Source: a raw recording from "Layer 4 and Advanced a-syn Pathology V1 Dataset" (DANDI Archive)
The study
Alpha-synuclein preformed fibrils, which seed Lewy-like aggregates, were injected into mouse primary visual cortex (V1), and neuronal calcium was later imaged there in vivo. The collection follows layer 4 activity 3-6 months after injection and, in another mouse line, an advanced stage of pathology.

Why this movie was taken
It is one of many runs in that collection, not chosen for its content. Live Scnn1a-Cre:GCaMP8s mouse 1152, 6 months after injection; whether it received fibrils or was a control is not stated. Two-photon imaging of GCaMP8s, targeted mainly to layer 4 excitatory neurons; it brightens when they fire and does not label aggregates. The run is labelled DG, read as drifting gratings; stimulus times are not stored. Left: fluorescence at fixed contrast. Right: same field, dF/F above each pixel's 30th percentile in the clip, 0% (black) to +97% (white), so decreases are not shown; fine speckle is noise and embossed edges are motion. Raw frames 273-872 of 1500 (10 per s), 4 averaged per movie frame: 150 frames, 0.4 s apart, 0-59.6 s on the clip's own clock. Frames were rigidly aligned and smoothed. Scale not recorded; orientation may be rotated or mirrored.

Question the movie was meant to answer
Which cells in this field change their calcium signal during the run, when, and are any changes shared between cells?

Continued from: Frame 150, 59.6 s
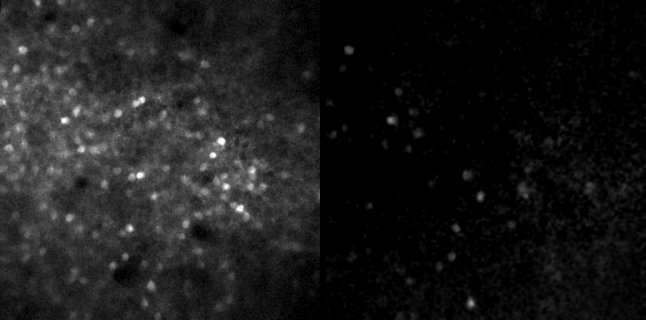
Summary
Layer 4 excitatory neurons in V1 receive thalamic and recurrent input, and firing lets in calcium that GCaMP8s reports. Here a small, changing set of neurons was active against a shared signal from neurites and out-of-focus cells. That signal rose at 0.8 s, lasted about 5 s and returned many times, with quiet spells near 10-11.6, 30-31, 37-39.6 and 55 s. Some neurons fired briefly; others stayed raised for seconds, probably through repeated spiking. One clustered neuron peaked at 13.6 s, was intense from 16.0 s and declined in steps from near 20 s until about 24 s. A scattered group fired nearly together at 23.2-24.8 s, and about half of it returned at 28.8 s. Neurons switched on in sequence at 33-34.4 s. Two left-side neurons and one below the center, bright together at 34-37 s, were active together again at 51-53 s. Two clustered neighbours peaked one after the other at 47-49 s. A field-wide rise at 57.6 s left many somata dark against brighter surroundings; as it drained, another scattered set fired. A slight sideways tissue shift accompanied many shared rises.

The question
Largely. The movie shows which somata brighten and when: the left-edge pair at 6.4, 12.4, 16 and 18.8 s, the clustered neuron at 13-20 s, the left-side, bottom and below-center cells at 34.4 s, and the cluster's lower neighbour at 48.4 s. Some changes are shared: scattered somata rise together near 24.0 s and partly again at 28.8 s, and broad neuropil rises recur. More somata tend to be active when the neuropil is up, yet most do not follow it, and the active sets change. The shared signal is probably mostly neuronal: when it rises, labelled somata almost never lose raw brightness, so the dark holes at 18.4, 43.6 and 57.6 s mark silent cells rather than tissue leaving focus. Some axial movement cannot be excluded. Without stimulus times or fibril status, tuning, cause and pathology cannot be judged.

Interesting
1. Two distant neurons, the upper left-side one and the one below the center, are bright together at 34-37, 51-53 and, less strongly, 58.4-59.6 s; the lower left-side neuron joins the first two times. Their traces correlate at about 0.7-0.8. They may share a preferred grating or belong to one ensemble. Confidence is moderate: three episodes are few, and the upper left neuron also fires without the others, at 32.8, 40.8 and 49 s. Correlations over all 1500 frames, compared with time-shuffled traces and stimulus logs, would test this.

2. Broad rises return every few seconds, but irregularly, at intervals of about 1 to 8 s with no clear period. A spontaneous run from the same mouse 3 months earlier shows similar rises, also irregular, so gratings are not required for them. Arousal or internal dynamics could pace them. Confidence is moderate. Stimulus, running and pupil records, plus a calcium-insensitive reference fluorophore, would separate these.

3. The clustered neuron that was sustained at 18.4 s fires again at 48.4 s. It may be strongly driven or unusually excitable. The recurrence is fairly certain, the cause unknown. Repeated gratings, spike inference and later aggregate staining would help.

